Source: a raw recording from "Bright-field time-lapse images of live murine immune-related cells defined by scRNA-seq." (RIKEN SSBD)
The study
Single live mouse cells were filmed, then isolated with an automated cell picker and profiled by single-cell RNA sequencing, which gave each cell its type. One set covers three cell lines (T cell, leukemia, hematopoietic progenitor), the other primary blood cells (CD4+ T, CD8+ T and B cells).

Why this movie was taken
It is one of many single-cell recordings collected to pair label-free images with sequencing-defined cell types; it was not chosen for any event. This cell was assigned to the leukemia line; the three lines were apparently imaged as a mixture (inferred from the file name). Greyscale bright field, Nikon Ti2-E inverted microscope, 20x objective, one focal plane. There is no fluorescent marker: brightness is optical contrast and depends on focus. 30 frames, 1 min apart, 0 to 29 min. The field is a 32 x 32 µm crop, enlarged 4x from 100 x 100 pixels (0.08 µm per pixel as shown), so fine detail is limited. The crop appears re-centred on the cell in each frame, so travel across the dish cannot be read. Contrast is fixed. No treatment or control is recorded; medium, temperature and substrate are unknown.

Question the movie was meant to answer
What do the outline, size and internal texture of this cell look like in bright field, and do they change over 29 min?

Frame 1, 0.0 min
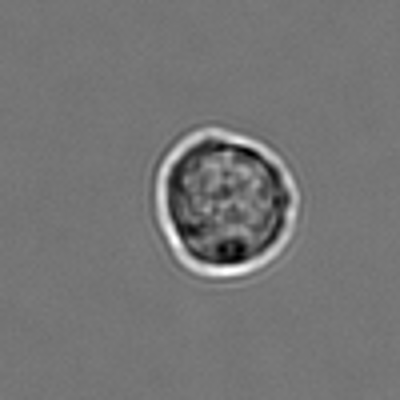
This is a single mouse leukemia-line cell that at this moment is rounded and unspread, probably because cortical actomyosin under the membrane holds tension against internal pressure. Whether it touches the dish is not recorded, and other cells of the same line in this collection send out long protrusions, so roundness is this cell's present state and not a fixed trait of the line. In leukemic blasts generally, a large nucleus fills most of the volume, leaving a thin shell of cytoplasm that holds mitochondria, vesicles and sometimes lipid droplets. Contrast here comes only from refractive index and focus, so the identity comes from sequencing, and the movie asks whether outline, size and texture hold steady over half an hour.

At the start the cell looks intact and viable: a continuous, sharply refracting edge encloses a body about 11 to 12 µm across, with no membrane rupture, shrinkage or large blebs. The cortex is not perfectly even, as the outline bulges into two shallow corners about a quarter-turn apart, which may be small protrusions or local slackening of the cortex. The mottled central region is probably nucleus seen through overlying cytoplasm, but no nuclear envelope can be traced with confidence. A compact pair of dark bodies lies against the cortex at one side, probably dense granules, lipid droplets or vesicles pushed to the margin by the nucleus. No cleavage furrow or chromosome plate is evident, so I read it as probably in interphase.

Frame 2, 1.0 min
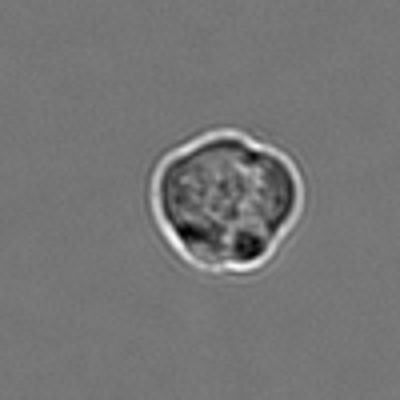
The cell is actively reshaping its cortex. Within one minute the nearly round outline has become lobed, with several broad bulges separated by shallow inward bends, and the body is slightly wider and shorter at about the same projected size. Uneven actomyosin tension probably causes this: cortex that contracts draws inward, while internal pressure pushes softer stretches out. The earlier corner on one flank is now part of a smooth bulge, so it was a transient deformation rather than a fixed feature.

The contents shift too. The dark paired bodies have moved roughly 1 to 1.5 µm along the margin and now form one compact mass in a lobe, while a second dense patch nearby has become more prominent. Cytoplasm carried by the deforming cortex could do this, but rolling of an unattached cell or a focus change could also contribute. The edge stays continuous without shrinkage, which argues against membrane rupture, though one interval cannot rule out early stress.

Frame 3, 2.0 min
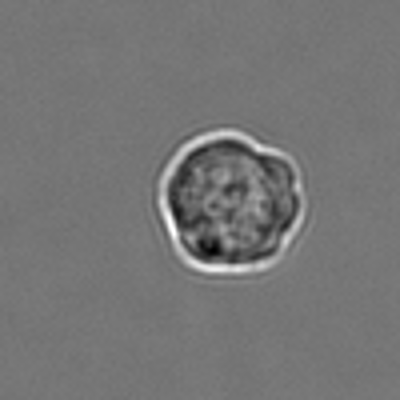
The cell keeps remodelling its cortex, and its contents are now more clearly partitioned. A large rounded interior is set off by a curved boundary from a lobed cap about 2 µm deep on one flank, with inward bends of the outline at both ends of the arc. The rounded mass is probably the nucleus, with cytoplasm squeezed into the cap by cortical tension. Alternatively, the arc is older cortex beneath a membrane bleb, but this flank already bulged a minute ago and has not clearly expanded, so I favour the first reading. A fold or a focus shift could also produce such a line.

Bends differ in how long they last. The lower indentation has smoothed out within a minute, whereas the upper bend, now at one end of the cap, has stayed in place and slightly deepened, as expected if cortical contraction is held there while it relaxes elsewhere. One of the two strong dark masses has faded, while the remaining one could be either of them, displaced 1.5 to 3.5 µm, so cell rolling or movement out of focus remains plausible. The cell is slightly narrower, but its edge stays continuous, with no sign of rupture.

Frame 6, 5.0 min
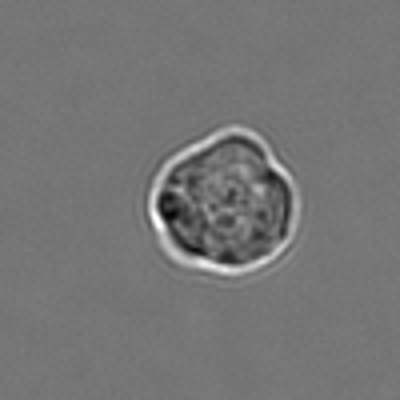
The cell absorbs its cap back into the main body, then pushes out new bulges elsewhere, so the weak points of its cortex keep relocating. By 3 min the cap is a blunt corner, and by 4 min the outline is nearly smooth. At 5 min broad lobes stand out on two other sides, with a sharp inward bend beside one. Local contraction and relaxation of actomyosin, with pressure driving cytoplasm into softer stretches, probably explains this.

The curved boundary is only partly traceable at 3 min and then fades. I therefore trust its reading as nuclear edge less; a resealing bleb, fold or focus change now fits as well.

The dense mass holds its place until 4 min, where a paler centre suggests clustered vesicles or droplets. At 5 min a similar mass lies about 4.5 µm along the margin, roughly 60° round the cell. The rest of the contents does not make that turn: a second dark patch at the base shifts by less than 10°, and the remaining texture best fits a turn of about 10° in the same sense. Simple rolling in the plane is therefore unlikely; cortical flow carrying the mass, tilting of the cell, or a different granule coming into focus would fit better. Diameter stays near 11 to 12 µm with an unbroken edge.

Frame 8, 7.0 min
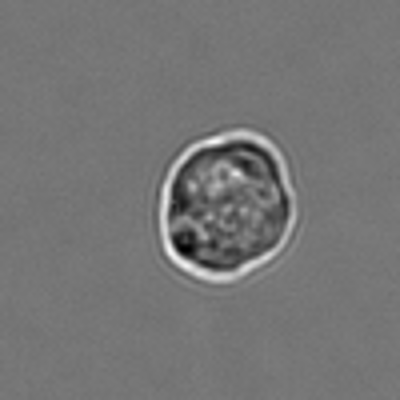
The cell's margin and contents now turn together in one direction, so its outline is not simply bulging at random sites. Over two minutes the dense mass moves about 3 µm along the margin, nearly 40° about the cell centre, back toward the place it held at 4 min. The central texture, including a bright interior patch, turns about 30 to 35° the same way, and the inward bends of the outline move by roughly 40 to 60°. A smaller dark patch behind the mass follows more slowly.

A turn shared by centre, margin and outline favours the whole cell rotating in place over granules merely drifting or coming into focus. The cortex is also changing shape while it turns, because the bends move somewhat further than the contents and new ones appear. What drives the turn is not visible: uneven cortical contraction pushing against a loose contact with the dish, or currents in the medium, are both possible.

By 7 min the cell is slightly elongated, about 11 by 12 µm. The mass again has a paler centre, supporting a vesicle or droplet cluster. The unbroken edge shows no sign of rupture.

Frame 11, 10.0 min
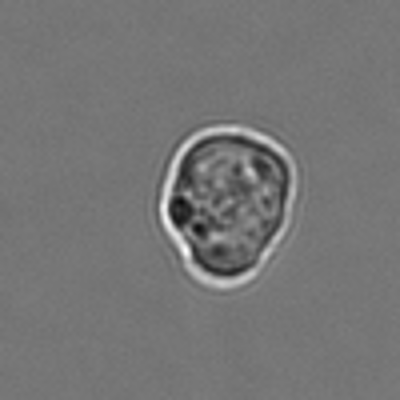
The cell first relaxes toward a rounder form, then polarises sharply. The lower flank's bends mostly smooth out by 9 min. Within the next minute the cell becomes pear-shaped, about 11 by 13 µm, with one blunt lobe below a waist roughly 7 µm wide. Cortex contracting on both sides of that waist probably squeezes contents toward a softer end. The lobe holds textured material and a dark patch, so it looks less like a fresh, clear membrane bleb and more like a broad cytoplasm-filled protrusion. The waist is shallow and no chromosome plate shows, so nothing here indicates division.

The contents also reverse the turn of the previous two minutes. The dense mass slides about 2.3 µm back along the margin, some 33°, away from where the lobe forms, and ends near its position at 5 min; the central texture turns back by about 20°, mostly in the last minute as the lobe appears. The cell is thus rocking and not rolling steadily, with the mass moving somewhat further than the interior. A smaller dark body keeps about 2 µm from it and becomes distinct by 10 min, suggesting neighbouring organelles carried together. The edge remains unbroken.

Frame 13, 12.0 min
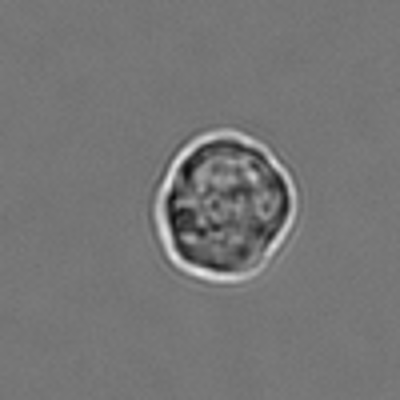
The cell takes its lobe back within a minute, showing that the pear shape was a brief, reversible cortical deformation rather than a stable front. By 11 min it is rounder, about 11.5 by 12 µm; renewed contraction around the lobe, or relaxation at the waist, would both return the contents to the body. By 12 min the formerly pinched flank bulges outward, while shallow bends appear along the top and low on the opposite side. Beside that last bend, a small pale cap could be an early bleb or just local defocus.

The dense mass now shifts by only about 0.7 µm, slightly back toward the old lobe site, and its small companion stays about 1.5 to 2 µm away. Bright and ring-like patches on the far flank hardly turn. Rolling has therefore mostly paused while the outline keeps changing, so rolling alone cannot explain the reshaping. The mass also loses contrast around a paler centre, which fits a vesicle cluster shifting slightly in depth.

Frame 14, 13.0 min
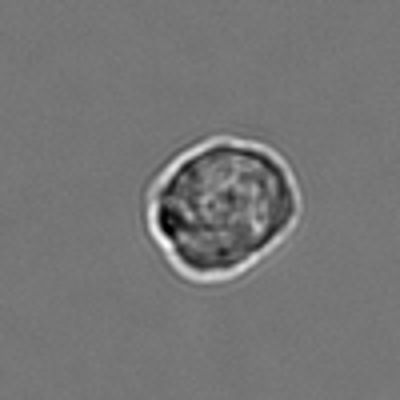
The cell squeezes inward along one lower flank and pushes outward at both ends of a new long axis, changing from slightly tall to oblong (about 12.5 µm across the long axis). Cortical actomyosin probably shortens along that flank, now nearly straight, and displaces cytoplasm into the two blunt ends. The pale cap there has disappeared: a small bleb pulled back in would fit, but simple defocus is not excluded.

The dense cluster moves by up to 1 µm outward into one end and becomes much darker, with a sharp inward bend just beside it. The cell may be packing its organelles into the bulge, although a shift in depth could also deepen their contrast. The opposite end holds a smoother, paler-textured layer nearly 2 µm deep, probably organelle-poor cytoplasm.

Ring-like and bright material on that side slips about 1 µm, a turn of roughly 15°, and a dark spot near the base apparently moves almost 2 µm in the same sense. Such a turn would shift the centre very little, so the still centre does not exclude slow rotation. The dense cluster, however, keeps its angle and only moves outward, so the contents are not turning as one rigid body; partial rotation combined with local cytoplasmic flow fits best. The edge remains unbroken.

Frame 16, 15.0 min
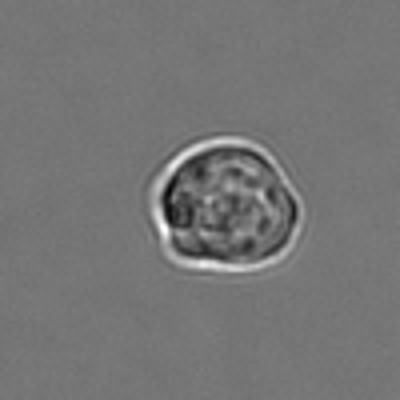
The cell tightens its cortex along several flanks at once, then relaxes most of them within a minute. At 14 min nearly straight edges meet at blunt corners. By 15 min the upper side is a smooth dome, while the base has flattened into a shallow dent and the cell is slightly shorter. Unevenly contracting actomyosin would explain this.

Opposite the dense cluster, a smooth, pale crescent about 1.5 µm deep lies outside a dark inner line at 14 min. By 15 min that flank is rounded and only faint arcs remain. This could be a small bleb whose cortex re-formed, or displaced organelle-poor cytoplasm; a fold or defocus also remains possible.

The cluster stays beside its inward bend, shifts inward by less than 1 µm and lightens into ring-like outlines. That supports grouped vesicles or droplets and suggests that much of its darkness at 13 min came from depth rather than packing. The central texture turns about 10° by 14 min, in the same sense as a minute earlier, while the cluster does not share the turn. By 15 min discrete dark patches surround the centre and cannot be matched securely to earlier ones, so any further turn is untested. The edge remains unbroken.

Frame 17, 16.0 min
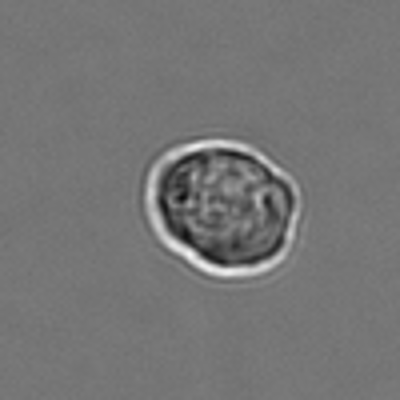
The cell absorbs one small bulge and raises another on the far side. The lower corner beside the dense cluster is pulled in, the flank above it rounds outward, and one oblique inward bend replaces the side notch and flattened base. On the opposite flank, two shallow bends now frame a low lobe about 4 µm wide. Local actomyosin contraction at its edges, with pressure pushing the softer cortex between them, probably shapes it. The lobe has a pale outer zone beside a dark elongated streak, so it could be cytoplasm-filled or an early bleb; a smooth margin alone cannot decide.

The dense cluster moves about 1.5 to 2 µm along the margin, away from the bend, and narrows to one very dark spot with fainter material beside it. It no longer tracks a bend, so the two were not firmly linked. Material in the centre and opposite flank appears to turn the same way, but only by about 10 to 15°, against roughly 30° for the cluster. A small rotation of the contents with extra local flow at the cluster fits better than either alone, although tilt could contribute. Overall size holds, and the edge stays unbroken.

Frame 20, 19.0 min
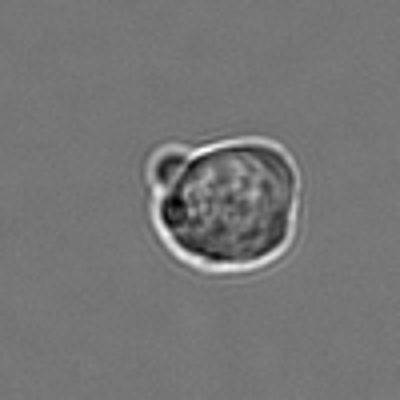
The cell now forms its first clear bleb, a rounded bulge about 3 µm across beside the dense cluster. It absorbs the far-side lobe by 17 min and holds a blunt shoulder near the cluster. At 18 min bends frame this shoulder, which still contains textured cytoplasm. Within the next minute the body edge draws in beneath it, leaving the smooth-contoured bulge outside.

Actomyosin probably contracts around the shoulder while pressure drives fluid through a weak patch of membrane–cortex attachment. The edge crossing the bleb's base could be the original cortex left behind, or a narrowed neck; a vesicle pinching off also remains possible. This makes a bleb reading of the earlier pale caps more plausible, without proving it.

The dense cluster shifts about 1.4 µm toward the base by 18 min, then compacts against the margin just below the bleb, so it does not enter it. The body stays about 11 to 12 µm across with textured contents, without visible collapse; one bleb cannot distinguish normal cortical dynamics from early stress or apoptosis.

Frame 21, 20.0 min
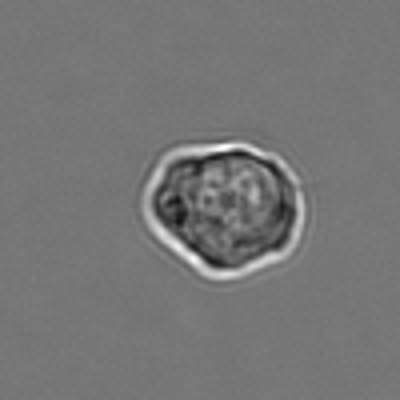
The cell takes its bleb back into the body within a minute, so the neck was not a committed pinching-off site. A broad, blunt shoulder now occupies that flank, the edge that crossed the bleb's base is no longer traceable, and mottled cytoplasm reaches almost to the outer margin. In other blebbing cells, actomyosin reassembles under the bleb membrane and pulls it in while the old cortex at the base breaks down. That fits here, though simple relaxation of the constriction could also let cytoplasm fill the bulge. No separate vesicle is visible.

The dense cluster moves little but breaks into irregular dark spots, with paler cytoplasm now between it and the margin. The bulge therefore seems to have widened around it.

The cell lengthens to about 13 µm across while two lower flanks straighten or bend inward, probably by local contraction. Opposite the cluster, a dark inner arc lies about 1 µm beneath a thin pale crescent with a small kink in the rim, possibly a new shallow bleb or a fold. Quick recovery favours an active cortex, without excluding stress.

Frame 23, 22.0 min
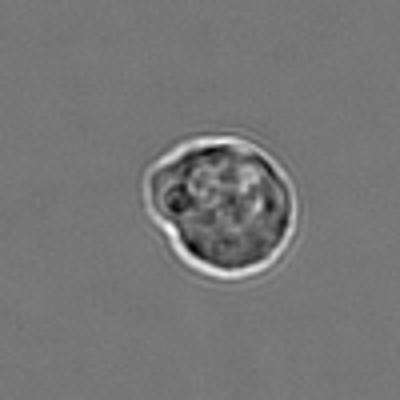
The cell first evens out its outline, then pushes a blunt lobe from the same flank that blebbed at 19 min. By 21 min the lower bends relax and a low peak rises on top; by 22 min that peak has become a smooth dome. Two inward bends, the lower one sharper, now frame a lobe about 6 µm wide at its base. Actomyosin probably tightens at these bends while pressure pushes out the softer cortex between them. Repeated bulging here suggests a lasting weak stretch, so weak points may not all relocate as I first thought.

The lobe's outer zone is pale, but the dense material sits within it, about 1 µm below the margin, so it resembles a cytoplasm-filled protrusion more than the clear bleb. That material shifts about 1 µm by 21 min, then stays put as a ring about 2 µm across. A single large vesicle or droplet now fits as well as a cluster, although focus can also produce rings.

Opposite, the kinked crescent fades without enlarging. The edge remains unbroken.

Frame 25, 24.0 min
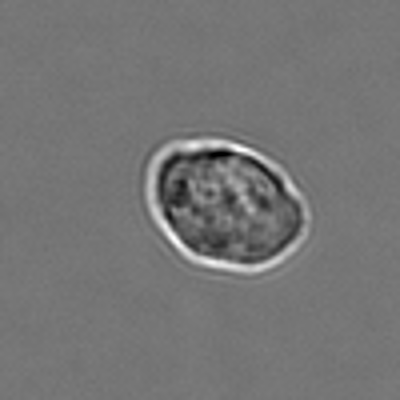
The cell takes in its blunt lobe and then stretches along an oblique axis, pushing a new bulge from the opposite flank. At 23 min the lobe is broader and its lower bend shallower. A minute later that flank is nearly straight, and the cell measures about 13.5 by 10.5 µm. Actomyosin probably shortens along the two long sides, and the pressure drives fluid toward the ends.

The new bulge, with a sharp bend at its upper edge, holds smooth, even material. A dark body behind it barely moves, yet its distance from the margin grows from about 2 to 3 µm. This suggests that organelle-poor cytoplasm flowed in without whole-cell rolling. At 23 min a thin arc ran about 1 µm beneath this flank, possibly cortex separating from membrane before bulging, although a fold or defocus could look the same.

The dense ring shifts about 1 µm and breaks into irregular spots, which again favours a cluster over one large vesicle, unless it tilted. The edge remains unbroken.

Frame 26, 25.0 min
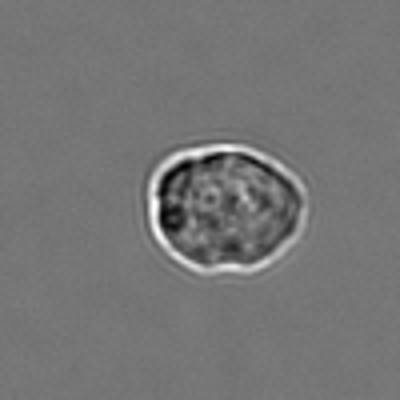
The cell draws its new bulge back toward the body and tightens its cortex at other sites, shortening from about 13.5 to 12.8 µm. The sharp bend above the bulge smooths out, leaving a blunt tip, while a shallow dent about 3 µm wide forms in the previously straight lower flank. Local actomyosin contraction would explain both changes.

On the flank that blebbed at 19 min, two slight bends now frame a shoulder about 4 µm long, with a dark line beneath it from the upper bend toward the lower. This could be cortex left behind as the membrane bulges, supporting a persistent weak stretch, but a fold or focus change is equally possible and the shoulder barely protrudes.

The dense material slides nearly 2 µm along this flank, settling against the margin as a dark ring with a pale centre. The central texture, the far side and the long axis all turn about 10° in the same sense, while the dense material turns about 23°. The cell therefore appears to rotate slightly, with local flow adding to the movement of the dense material. The returning ring keeps a single large vesicle possible alongside a cluster. The edge remains unbroken.

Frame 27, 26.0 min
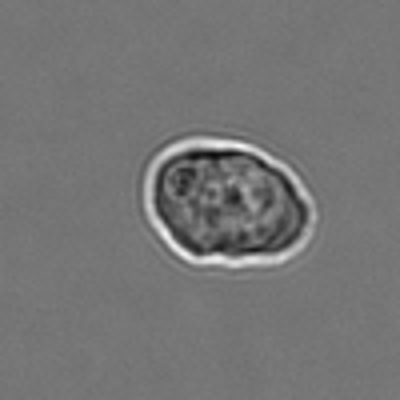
The cell stretches again along its oblique axis, from about 12.8 to 14 µm, refilling the end that bulged at 24 min. Two slight bends mark the flank leading to this blunt end, and the base flattens around a small notch. Actomyosin shortening along these sides would drive cytoplasm back into an end that stays comparatively soft. The projected area also rises by about 5%, which could mean slight flattening or a change of focus and does not by itself show growth in volume. Inside the blunt end's lower margin, fine dark arcs lie 1 to 2 µm beneath the edge; cortex lagging behind membrane could produce them, as could folds or focus.

The opposite shoulder becomes a smooth dome. The dense ring leaves the margin there, and a looser group of dark spots now lies about 3 µm away, roughly 2 µm inside the edge. If this is the same material, it has moved about 40° round the cell, while the central texture and the far side turn only about 8° in the same sense, undoing most of the previous minute's turn. Most of its movement was therefore local flow. It also lies where the dark line ran at 25 min, so that line may have been granular material rather than residual cortex. The broader rim suggests a focus shift, which could account for the cluster's fading. The edge remains unbroken.

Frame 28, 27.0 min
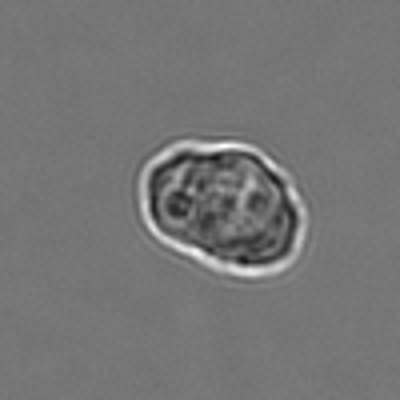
The cell keeps its overall length, about 14 µm, but redistributes contraction around its cortex. The dome beside the dense material becomes a blunt corner with straighter sides, a shallow inward bend forms along the top, and the notched base becomes a long, slightly dented oblique flank. The opposite end rounds out downward, as though cytoplasm is squeezed there by local actomyosin shortening.

Inside that end, dark wavy arcs are stronger and lie about 1 to 2.5 µm beneath the margin. Their persistence for a second minute makes a momentary focus effect less likely, but they could be residual cortex, membrane folds or aligned organelles.

The loose dark spots give way to a compact body about 2 µm across with an off-centre pale spot. If these are the same material, it moves about 1.5 µm relative to the cell centre, while the central dark patch hardly moves. The long axis tilts in the opposite sense, so local flow fits better than whole-cell rolling. The edge remains unbroken.

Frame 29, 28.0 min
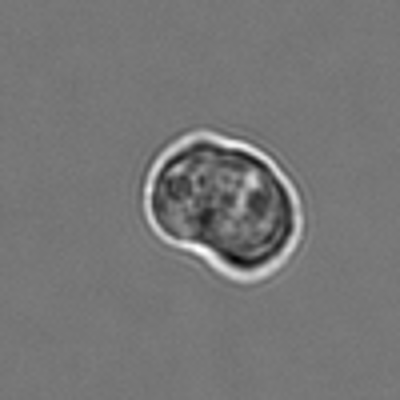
The cell draws its blunt ends in and concentrates contraction on its lower flank, shortening from about 14 to 13 µm. The slight dent there deepens into a smooth inward bend, probably through local actomyosin shortening, while the rims on either side round outward and a low corner rises on top. The shallow upper bend now lies nearly opposite, about 9 µm away. This faint waist resembles the one at 10 min; without a chromosome plate or a symmetric furrow, it does not suggest division.

In the lower end, the wavy inner arcs largely give way to a smoother line about 1 to 1.5 µm beneath the margin. Residual cortex being reorganised or membrane folds flattening as this end rounds would fit, but so would a focus shift.

The compact dense body moves just over 1 µm toward the upper flank and fades into a ring about 2 µm across. The central dark spot and the patch beyond it barely move, again favouring local flow over whole-cell rolling. The edge remains unbroken.

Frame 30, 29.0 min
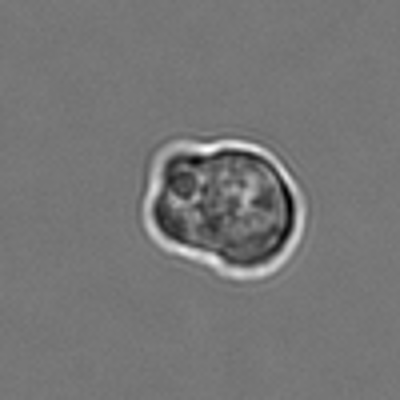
The cell ends the movie by raising another lobe on the flank that has bulged repeatedly. Two inward bends, one on the side and one close to where a corner stood a minute ago, frame a lobe about 5 to 6 µm wide around the dense body. Actomyosin probably tightens at both bends while cytoplasm presses into the softer cortex between them; the lobe's broader, dimmer rim suggests that it also tilts out of focus. The lower dent shrinks to a sharper notch, so the waist does not progress toward cleavage.

The dense body moves only about 0.5 µm but becomes a clearer ring, still about 2 µm across. This shifts my preference from a cluster toward one large vesicle or droplet. The central spots barely move. At the opposite end the inner line mostly fades, leaving smooth, probably organelle-poor cytoplasm.

Over 29 min, outline and texture changed almost every minute while the body stayed roughly 11 to 14 µm across, without visible rupture, division or sustained shrinkage. This favours an active cortex, though early stress cannot be excluded.

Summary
This leukemia-line cell stays compact and unspread, probably because its actomyosin cortex holds tension against internal pressure; whether it touches the dish is unknown. Where the cortex contracts, the outline bends inward; where it is softer, cytoplasm pushes out. The cell starts nearly round (0 min) and becomes lobed within a minute. Between 5 and 7 min outline, contents and dense marginal body turn together by roughly 30 to 60°, and by 10 min the contents have turned part of the way back, so the cell rocks and does not roll steadily. A pear-shaped lobe forms at 10 min and is withdrawn by 11 min. From 13 min the cell is usually oblong; most lobes last one or two minutes. A clear bleb appears at 19 min beside the dense body and is reabsorbed by 20 min. The same flank bulges again at 22 and 29 min, while the opposite end fills at 24 and 26 min. Late in the movie the contents turn by only about 10° one way (24–25 min) and back (25–26 min), while the dense body moves two to five times further, so local flow adds to slight rotation. The edge stays unbroken, with no division. Actomyosin was not imaged, so this mechanism is inferred.

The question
The movie answers this partly. The outline changes clearly and reversibly: nearly round at 0 min, pear-shaped at 10 min, lobed at 16 min, dented at 25 min and two-lobed at 29 min. Size in projection is steadier. The cell is about 11 to 12 µm across at first, and its long axis reaches about 14 µm at 26–27 min while the short axis narrows. Projected area stays within about 6% of its mean until 25 min and is then about 5% larger at 26–29 min, which focus or flattening could explain; volume cannot be measured from one plane. Internal texture is mottled throughout, with a dark marginal body that becomes a ring by 29 min, but focus and tilt could cause much of that change.

These features do not define the leukemia line. Two other leukemia-line cells in the collection send out long protrusions, reaching about 20 µm or more end to end, which this cell never does. A T-line cell shows similar shallow lobes, while a progenitor-line cell stays closer to a circle. A few cells cannot show which differences belong to the lines.

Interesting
1. The flank beside the dense body bulges repeatedly (19, 22 and 29 min). This could be a persistently weak cortical patch or early polarity. Confidence is moderate for the recurrence but low for the cause, because the cell's slight turning may bring different cortex there. Imaging labelled F-actin, myosin and ezrin in 3D, with and without myosin inhibition, would test it.

2. The bleb disappears within a minute (19–20 min). In other cells, a cortex re-formed inside a bleb takes 1 to 2 min to pull it back [PMC4632591], so this speed fits ordinary contractile retraction, though early stress or imaging damage could also cause blebbing. I am fairly sure of the retraction and unsure of the cause. Frames seconds apart with annexin V, a viability dye and reduced light would separate these.

3. The cell rocks, turning about 30 to 40° one way in two minutes (5–7 min) and partly back by 10 min. Uneven cortical contraction against a loose contact, or currents in the medium, could drive it. I am fairly sure of the turn and its reversal, not of the cause. Filming neighbouring cells and inert beads in the same field, with and without myosin inhibition, would separate the two.

4. The dense body alternates between a dark mass, spots and a ring about 2 µm across (10, 25 and 29 min). It could be one vacuole or droplet, or a cluster of vesicles; I lean weakly toward one body, and its identity across frames is uncertain, especially across its jump between 4 and 5 min. Focal stacks with lipid-droplet and lysosome dyes would resolve it.

